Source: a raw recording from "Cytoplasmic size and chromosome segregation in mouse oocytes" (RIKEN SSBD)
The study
The authors artificially decrease or increase the cytoplasm of mouse oocytes, film controls alongside, and examine the acentrosomal spindle, chromosome alignment and anaphase entry in meiosis I.

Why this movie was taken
It is one raw recording of many, made to compare oocytes with different cytoplasmic volumes. Whether this oocyte is halved, doubled or a control was not recorded, and it was not chosen for what it shows. Left panel: confocal fluorescence, maximum projection of 11 planes 4 µm apart; green (EGFP) is probably spindle microtubules and magenta (mCherry) probably chromosomes, both inferred because the archive names no markers. Right panel: transmitted light, middle plane only. Scale 0.119 µm per pixel, field 53 µm, so a cell may not fit in view. 199 frames, about 4.87 min apart, 0 to 963.8 min; stage at the first frame unknown. 24 frames are missing and black. Whole-field jumps are probably the microscope re-centring on the chromosomes. Images are smoothed, gamma 0.8, with fixed contrast per channel; bleaching is uncorrected. Depth is lost in the projection.

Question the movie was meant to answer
How do the spindle and chromosomes behave over time in an oocyte of a given cytoplasmic size, and does the cell divide during the recording?

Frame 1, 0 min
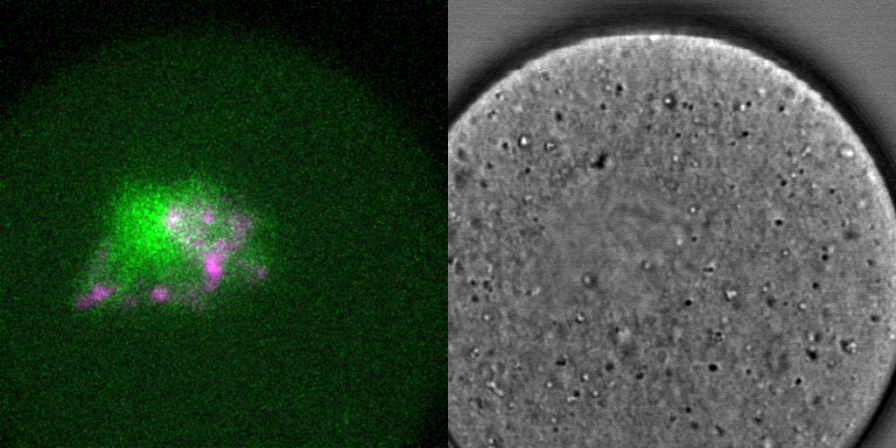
This mouse oocyte appears to be in early prometaphase of meiosis I, after nuclear envelope breakdown, with its microtubules gathered but not yet organised into two poles. The probable microtubule marker is densest in a diffuse mass about 10 to 15 µm across. The probable chromosome marker forms uneven clumps, mostly along one side of the mass and at its edges, with no aligned plate. No nuclear outline remains, and transmitted light shows only a smoother, granule-poor area around the spindle region.

Mouse oocytes lack centrioles. In other work, microtubules nucleate near chromatin and at many acentriolar organising centres, and motors then sort them into a bipolar spindle over hours. Kinetochores align the paired homologs, and the spindle migrates to the cortex. Once the checkpoint is satisfied, APC/C triggers anaphase and a small polar body is pinched off.

The experiment asks how cytoplasmic volume affects this sequence, since it sets the supply of spindle components and dilutes the checkpoint signal made at kinetochores. The visible cortex suggests a diameter near 60 µm in this plane, smaller than a typical intact oocyte (70 to 80 µm). Halving is possible, but the plane may miss the equator, so the treatment stays open.

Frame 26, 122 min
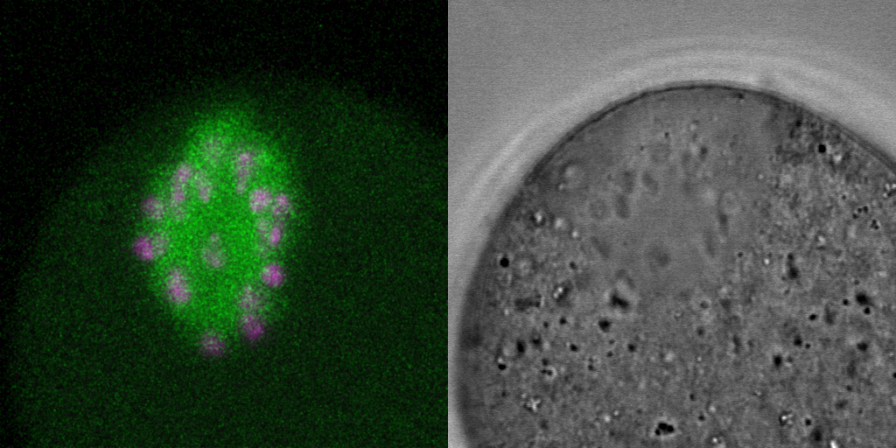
The oocyte has stretched its microtubules into an elongated array, but its chromosomes are not aligned, so it is still in prometaphase. By 39 min the microtubules had become a compact ball just under 20 µm across, with chromosome clumps pushed toward its surface. From 58 min the ball stretched into an ellipsoid, about 31 µm long at 83 min and 34 µm at 88–92 min. In other mouse oocytes, kinesin-5 and related motors drive this kind of sorting by sliding antiparallel microtubules apart; that is probably happening here. The array has since shortened to about 27 µm at a nearly constant width. Tilt in depth could explain this, or the two ends may not yet be stable poles, so bipolarity is not established.

The chromosomes have resolved into separate bodies, probably bivalents, many around the array's sides but spread along its length, some near the deeper end. Kinetochore attachments are therefore probably incomplete.

Elongation and some displacement have brought one end within about 4 µm of the cortex in projection, and the granule-poor zone, which excludes larger organelles, now reaches it. Active migration is possible, but depth is lost. No anaphase has occurred.

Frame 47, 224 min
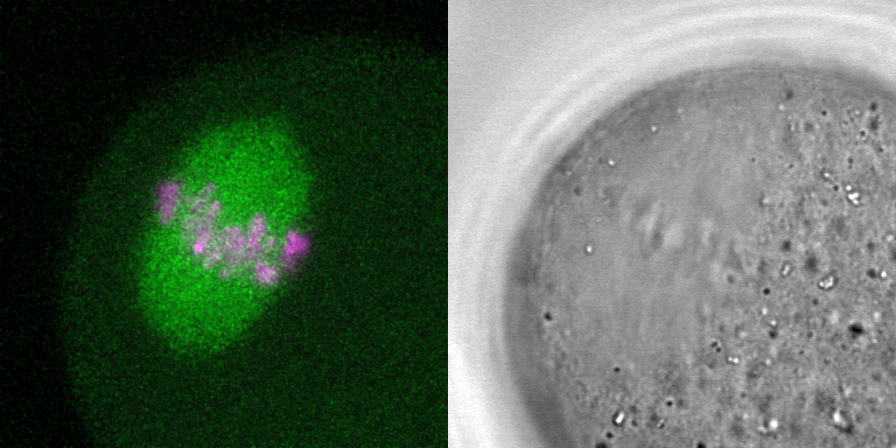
The oocyte has now congressed most of its chromosomes to the spindle equator and is approaching metaphase I. Until about 175 min the probable bivalents stayed scattered over a rounder microtubule mass, only 21–23 µm long in projection, because the spindle had shortened or tilted.

The change then came quickly. By 190 min the spindle had re-lengthened to about 26 µm, and some bivalents were drawn out along its axis, which suggests their kinetochores were being pulled toward opposite poles, though many were still scattered. Between 195 and 224 min they gathered from a cluster about 18 µm deep into an uneven band about 10 µm deep across a broad-ended, 28 µm barrel, with a few at its edges. Chromokinesin pushing and growing kinetochore fibres probably drive this, as known from other oocytes.

The spindle has also turned. At 122 min one end pointed toward the cortex, but by 214–224 min the axis lies nearly parallel to the nearest cortex, with both ends about 10–14 µm inside the projected cell outline. It is therefore off-centre but not migrating pole first. The chromosomes have not separated, so anaphase has not begun; the checkpoint is probably still active.

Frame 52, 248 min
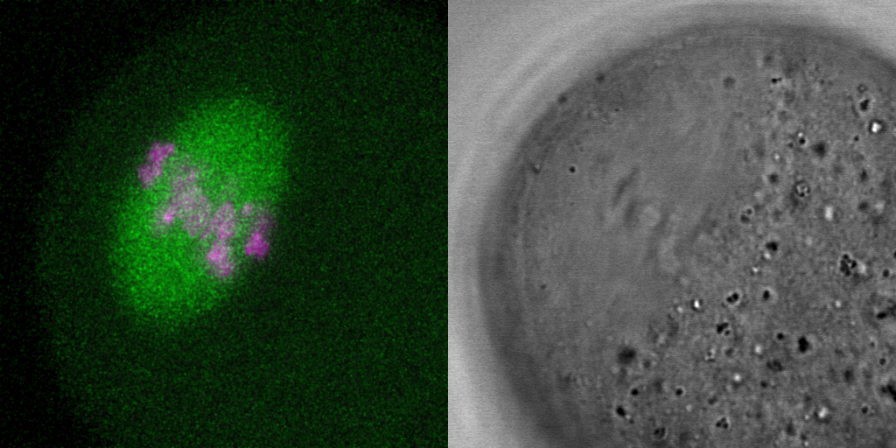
The oocyte is holding in late prometaphase, with no clear progress over these 24 minutes. The spindle remains a broad-ended barrel just under 30 µm long in projection, and the bivalents keep an uneven band around its middle rather than tightening into a flat plate.

Within the band they are not still. Those at the two edges change outline and tilt from frame to frame, and one near the inner edge sits farther toward the deeper pole at 243 min than at 234 min. These shifts of a few micrometres probably reflect kinetochore fibres growing, shrinking and correcting attachments while the homologs stay joined, though rotation in depth could contribute. In other mouse oocytes, stable kinetochore attachment takes hours, and bivalents at the spindle's rim can still be incompletely attached.

No sets of chromosomes are separating, so anaphase has not begun. The spindle also moves no closer to the cortex, so migration is not evident here.

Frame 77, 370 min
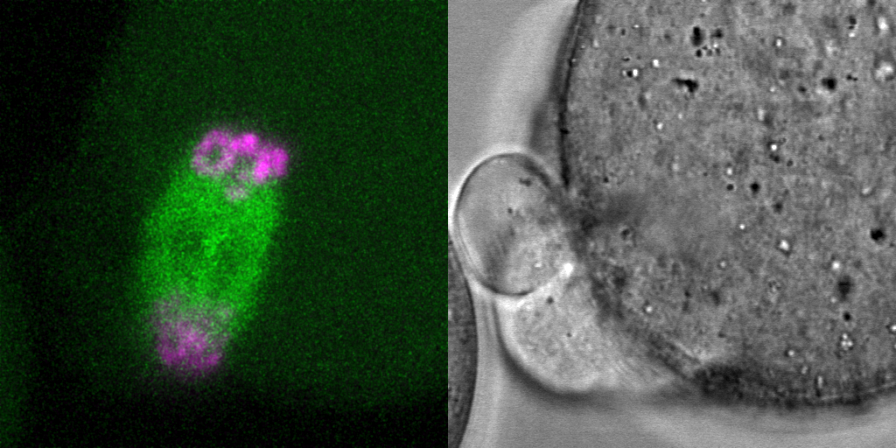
The oocyte has entered anaphase I and is swinging its spindle to send one chromosome set outward. Homologs were still joined at 350 min; by 360 min they formed two sets about 20 µm apart, now about 22 µm. Until then the oocyte kept refining a metaphase plate: bivalents looked scattered at 287 min, when the spindle may have tilted, and formed a band about 8–10 µm deep by 321–350 min. The switch suggests the checkpoint was satisfied. In other mouse oocytes, APC/C then destroys securin and cyclin B1, and separase cuts arm cohesin, releasing homologs while sister chromatids stay joined. Microtubules were sparse between the sets at 360 min but dense there by 370 min, as expected of a central spindle being built.

The spindle stayed roughly parallel to the nearest cortex until 365 min. The margin was smooth at 350 min; by 360 min a cleft indented it opposite the spindle middle, and by 365 min two smooth lobes stood out, so they arose with anaphase. Then, between 365 and 370 min, the spindle turned about 45 degrees relative to the cortex: one set moved from about 11 µm inside to within 2 µm of the projected edge, while the other sank deeper. In mouse anaphase II, furrow contraction and cortical attraction of both sets make a parallel spindle unstable in this way (PMC8448345); a similar process is probably acting here. Completed cytokinesis is not yet shown.

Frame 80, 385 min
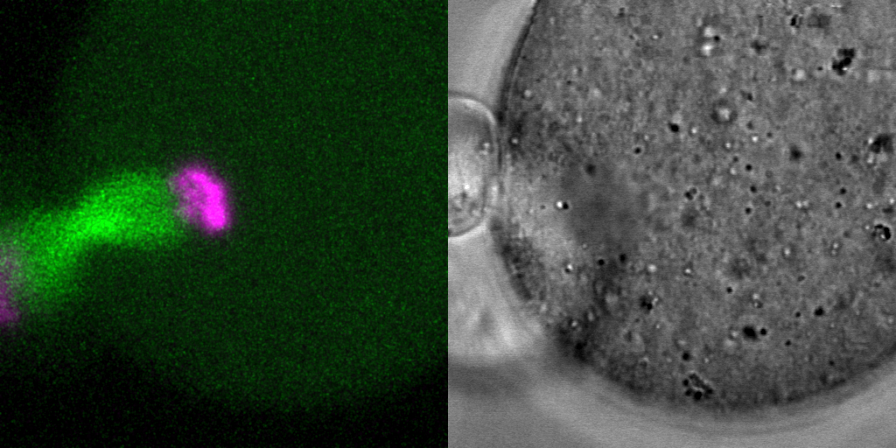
The oocyte is in late anaphase I, has finished turning its spindle end-on to the cortex, and is probably pinching off its first polar body. The spindle axis was about 17 degrees from the cell's radius at 375 min and points almost straight outward now. The outer homolog set overlies the smooth lower lobe outside the main cell margin, while the inner set lies about 17 µm inside, so that lobe is probably the emerging polar body. The upper lobe, about 14 µm wide, receives no chromosomes in projection and may be a separate fragment.

The sets were about 23 µm apart at 375 min and are at least 26 µm apart now, with the outer one cut off by the field edge. Between 375 and 385 min the microtubule array changed most: it narrowed from about 14 to 9 µm overall, to about 5 µm at its middle, became denser and bent near the cell margin. An actomyosin ring is probably squeezing the central spindle into a midbody precursor, as known from other oocytes, though a tilted view could contribute. The axis swung about 40 degrees in the field; only about half of that is turning relative to the cortex, so the cell probably turned too.

The inner chromosomes have packed into one dense bar. Microtubules still link both sets, so completed cytokinesis is not shown.

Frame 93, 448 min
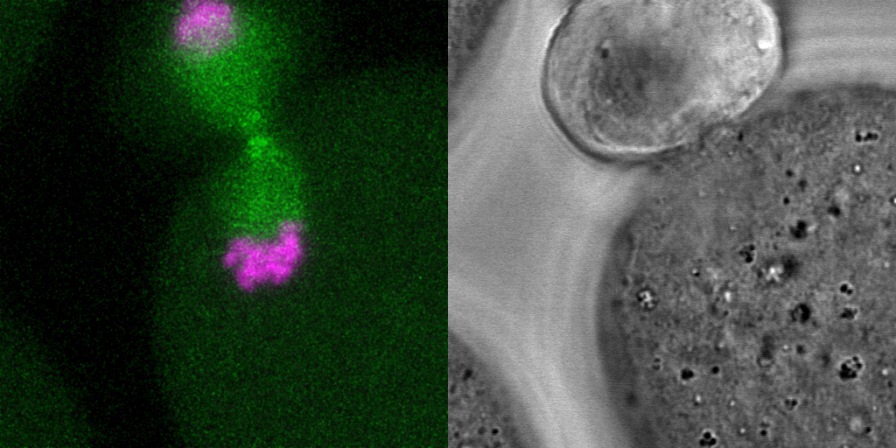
The oocyte has pinched off most of its first polar body, so the cell has divided except for a thin microtubule bridge. The probable central spindle narrowed at its waist from about 5 to 3 µm, and two small spots now flank a fainter gap there, which suggests a midbody. An actomyosin ring probably compacted it. The homolog sets are about 28 µm apart, little more than the 26 µm or so seen since 385 min with the outer set cut off, so squeezing rather than further separation dominated. Abscission is not shown.

The two outer lobes were still distinct at about 404 min. From 419 min only one rounded body, roughly 28 µm across, is in focus. The chromosome-free lobe may have merged with it, but a dark, unfocused patch lies within its outline at 443–448 min, so that lobe may instead sit above or below the polar body. Between 428 and 448 min this body and the spindle swung together by nearly 60 degrees, consistent with whole-cell rotation.

The inner chromosomes stayed compact until about 404 min, then loosened into an irregular, lobed band. No nuclear outline has appeared. In other mouse oocytes, rising cyclin B–CDK1 activity takes chromosomes straight to meiosis II; this may be starting here.

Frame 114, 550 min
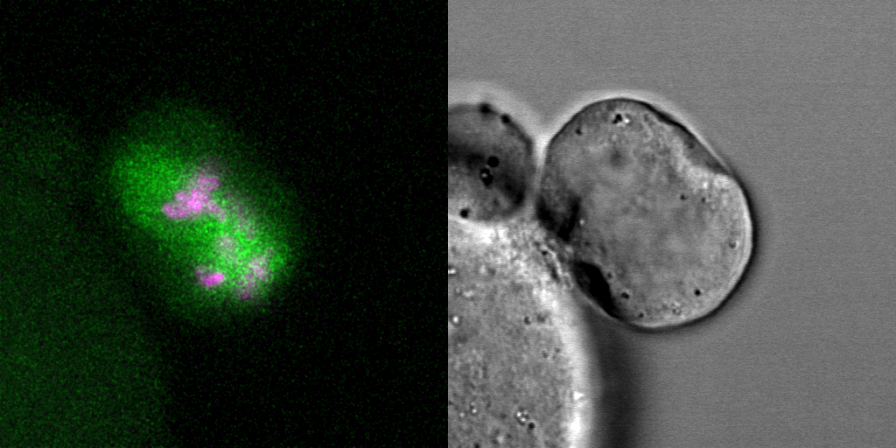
Both products of the division went straight into building meiosis II-like microtubule arrays, with no nuclear outline forming. The microtubule bridge was faint at 462 min and gone by 467 min, consistent with bridge disassembly or abscission, though membrane separation is not resolved. In the oocyte, the compact set loosened into separate bodies, probably sister-chromatid pairs, around a new microtubule mass. From 467 to 497 min chromosomes and microtubules together spread, the chromosomes from about 13 to 21 µm, with outliers at both ends and no plate.

The polar body's set scattered more slowly, between 467 and 497 min. The body is about 27 µm across, more than a third of the oocyte's diameter and so large for a first polar body (PMC11095938), and it probably inherited enough tubulin and CDK1 activity to support assembly. A spindle that lay side-on to the cortex until anaphase may explain this unequal yet generous split.

A second, smaller body came out from behind the polar body from 467 to 482 min, with faint microtubule-marker signal and no chromosomes. It is probably the chromosome-free lobe that rose at 365 min, so the oocyte seems to have shed a fragment as well as a polar body.

By 550 min the view has probably followed the polar body. Its microtubule array is elongated, roughly 24 µm, with clumped, unaligned chromosomes. The oocyte's chromosomes are out of view, so its metaphase II arrest cannot be judged.

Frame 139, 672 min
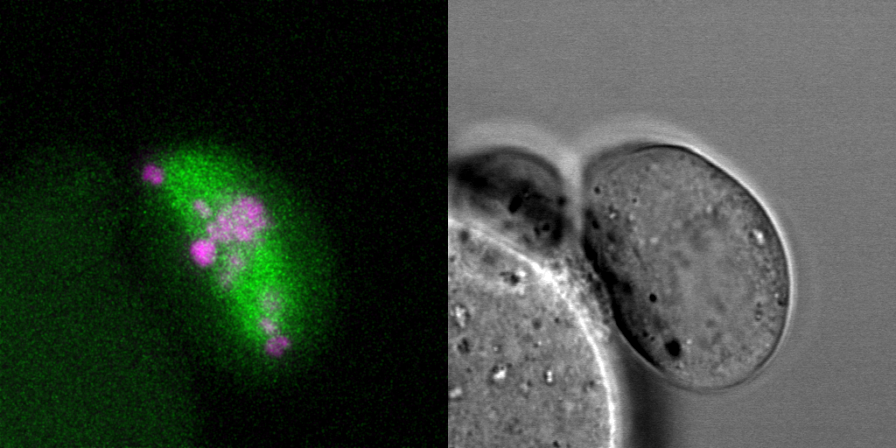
The polar body keeps an active microtubule array for another two hours but fails to form a stable metaphase plate. Its chromosomes remained scattered along the array, surrounded it like a loose ring at 613 min when it looked short, and spread along it again by 633 min. At 672 min they span about 27 µm, with a central cluster and single rounded bodies at both ends. No two matching sets have separated, so this looks like persistent misalignment rather than anaphase II.

The array and body repeatedly reoriented together. The body looked nearly round at 613 min but clearly elongated along the array by 633–672 min, so tumbling in depth probably explains much of the change. The array, now about 26 µm long, may also be pressing against the cortex. Poorly focused poles or unstable kinetochore attachments could prevent congression.

The smaller neighbouring body, about 15 µm across, shows no chromosomes. Its size matches the chromosome-free lobe that rose beside the polar body during anaphase I, so it is probably that fragment. The oocyte's own chromosomes remain out of view.

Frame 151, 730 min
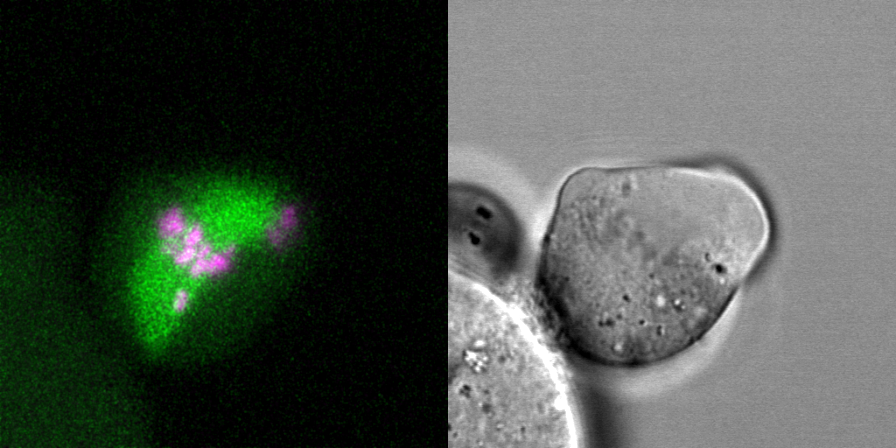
The polar body has now aligned most of its chromosomes: from about 691 to 720 min it kept a metaphase II-like plate, tightest at 711–720 min. Congression is incomplete, because small chromosome groups stay near both poles of a spindle that was about 30 µm long at 691–711 min. These probably lack stable attachment to both poles; if the polar body's checkpoint works, they could keep it active.

By 730 min the plate looks looser and the spindle is bent around it and clearly shorter, about 22–24 µm from end to end. Tilt may contribute, but the cell changed shape too. A smooth, granule-poor bulge rose at 720 min beside the outer pole and its chromosomes, then broadened as the elongated body, about 34 µm long until then, became more compact. The cell may be rounding up and pressing the spindle into less space, or the spindle may be shortening by itself; the movie does not separate these. Chromatin-derived Ran signalling, which remodels nearby cortex in mouse oocytes, might promote the bulge. Without two separating sets or a furrow between them, anaphase II is not shown.

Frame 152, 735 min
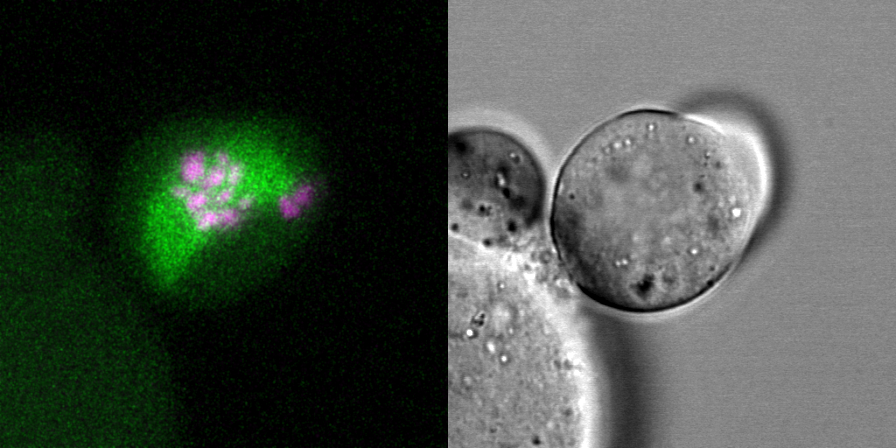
The polar body has probably rolled, turning its metaphase II-like plate toward the viewer. The narrow band has opened within one frame into a cluster of separate bodies about 9 µm across, partly ring-like, while the bent microtubule array spans about 22 µm. A plate seen more face-on would look like this, although chromosomes could also be losing alignment. The body near the inner pole is no longer distinct; it may have congressed or simply overlap the cluster.

The chromosome group beyond the outer pole stays apart and lies under the bulge, so complete alignment has still not been achieved. The bulge persists as a smooth cap, but the rest of the body now looks round. Granules in all three cells have changed together, so the transmitted plane has shifted in depth, and part of the rounding could be a change of section. Local cortical remodelling near the outer chromosomes remains possible. No two sets are separating, so anaphase II is not shown.

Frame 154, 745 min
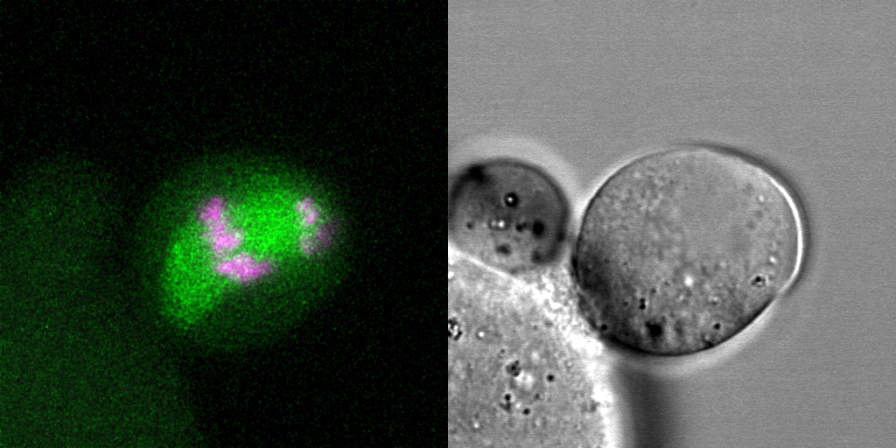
The polar body again shows its chromosomes as a plate seen nearly edge-on, supporting the idea that the open cluster at 735 min was mostly a tilted plate. The cluster closed through 740 min into a bent band about 11 µm long, made of two dense clumps, with microtubules on both sides.

The plate is also losing members, or revealing hidden ones. A small pair of bodies lies between plate and outer pole at 740 min, and by 745 min it joins the outer group in an arc, now about 10 µm from the plate. Those chromosomes were probably pulled poleward after losing, or never gaining, attachment to the opposite pole, though rolling could have exposed them.

This is still not convincing anaphase II: the larger set stays mid-spindle, and no matching set approaches the inner pole. The steep bulge has become a broad, smooth, granule-poor cap over the outer chromosomes, without a furrow, so local cortical remodelling remains possible.

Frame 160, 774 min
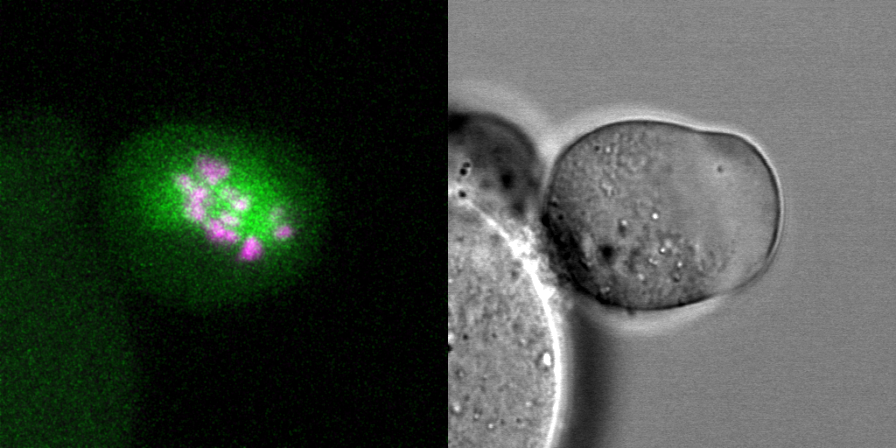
The polar body's spindle has probably tilted again, showing a metaphase II-like plate that is still incomplete. At 750 min the plate was a bent, edge-on band, but by 759 min it had opened into separate bodies, and by 764 min into a hollow ring about 7 by 10 µm. A ring is a known prometaphase and metaphase arrangement around a microtubule core, and its repeated opening and closing favours rolling over chromosome loss.

The outer group has changed in its own right: its arc split by 759 min into two smaller clusters. One now lies about 3 µm from the ring's edge, the other still near the outer pole. Some of these chromosomes may be moving back toward the plate, though tilt could shorten the gap. No matching sets are separating, so anaphase II is not shown.

From 759 to 774 min the granule-poor cap over the outer chromosomes became a broad bulge with shallow shoulders. Cortical actomyosin probably shapes it, but no furrow cuts inward.

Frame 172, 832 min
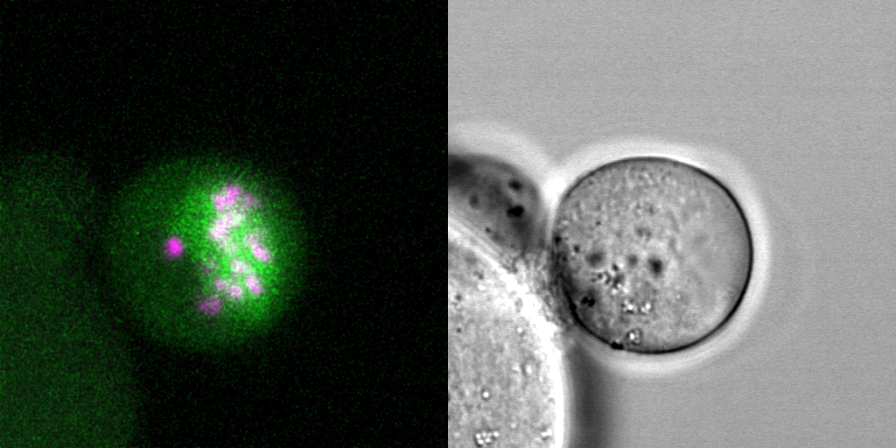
The polar body has lost its clear metaphase II-like plate, and one chromosome or small clump now lies apart from the spindle. At 784–793 min many chromosomes still lined the spindle's inner side, but by 813 min they formed a loose cluster, and by 832 min most spread over about 14 µm through the microtubules. The array stayed short throughout, about 18–20 µm in projection, so tilt alone is a less likely reason for the missing plate. A compact body at the cluster's edge at 813 min is probably the one now isolated about 4–5 µm away, toward the oocyte and outside the dense array. It may have lost stable microtubule attachment, although rolling could widen the apparent gap. One outlier without a matching set still does not indicate anaphase II.

The granule-poor bulge came and went: it nearly flattened at 784 min, stood out at 793 min, was almost gone by 808 min, stood out again at one shoulder at 818 min, and left a round body, about 24 µm across, at 832 min. Cortical tension may fluctuate, or the bulge may roll in and out of the focal plane. Either way, no furrow developed, so the earlier bulging did not lead to visible cytokinesis.

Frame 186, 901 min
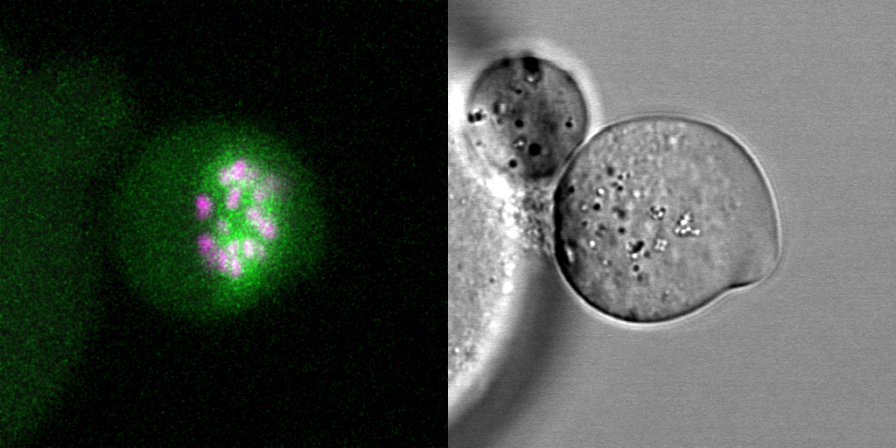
The polar body remains in a prometaphase-like state: its chromosomes surround a compact microtubule mass but form no plate. They cover about 14 by 10 µm at 901 min, with microtubules densest between them and no clear poles. The spindle has stayed about 18–19 µm long in projection throughout, so it is more likely truly short than seen end-on by chance.

The isolated chromosome was still apart at 842 min but had reached the edge of the array by 857 min. It was probably recaptured, although rolling could also have closed the gap. No two sets have separated, so anaphase II is not shown.

The cortex is more restless. A smooth, granule-poor bulge peaked at one shoulder at 857 min and vanished by 862 min. Another pointed away from the oocyte at 876 min and lay at the opposite shoulder, sharply notched, at 881 min; it was absent at 886 min. At 896 min one again pointed away from the oocyte, and by 901 min it was at that same opposite shoulder with a notch. The bulge therefore shifted twice in the same direction within five minutes. Dark granules stayed beside the oocyte and the chromosomes stayed in the outer half, so simple rolling is unlikely. Shifting actomyosin contraction, perhaps promoted by nearby chromatin, could explain it. The notch does not cut between chromosome sets, so it is not evidence of cytokinesis.

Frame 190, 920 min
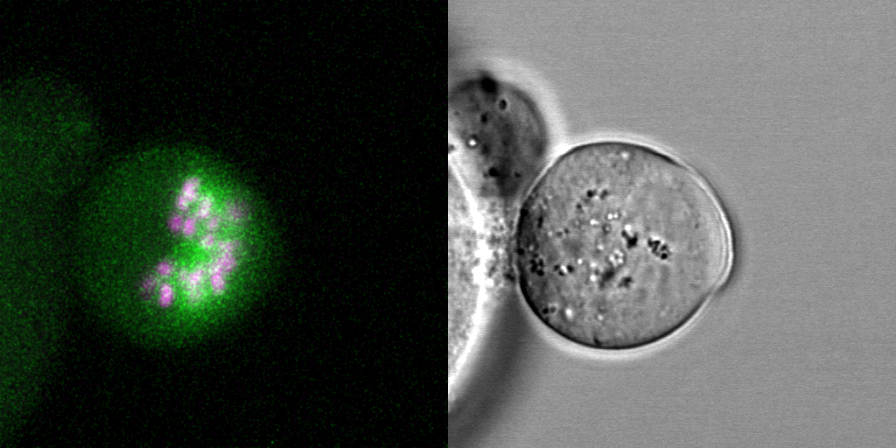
The polar body still forms no plate, but its cortex appears to carry a travelling bulge. From 901 to 910 min the granule-poor bulge and its notch swept about 40 degrees along the margin, roughly 8 µm, while the granules and chromosomes did not turn with them. The body was round at 915 min, and a smooth cap faced away from the oocyte at 920 min. This strengthens the case against simple rolling. Similar circling blebs in some embryonic cells form where cortex detaches or weakens, then close as actomyosin reassembles behind; something comparable probably happens here, though the bulge could also pass out of the focal plane.

The chromosomes have spread modestly, mainly at 915–920 min, into a crescent about 16 by 13 µm, open toward the oocyte. Microtubules remain dense inside and beyond its outer edge, without two clear poles, so chromosomes probably surround a poorly polarised array. The crescent could be a partly tilted ring. Neither two separating sets nor an inward furrow is visible, so anaphase II is not shown.

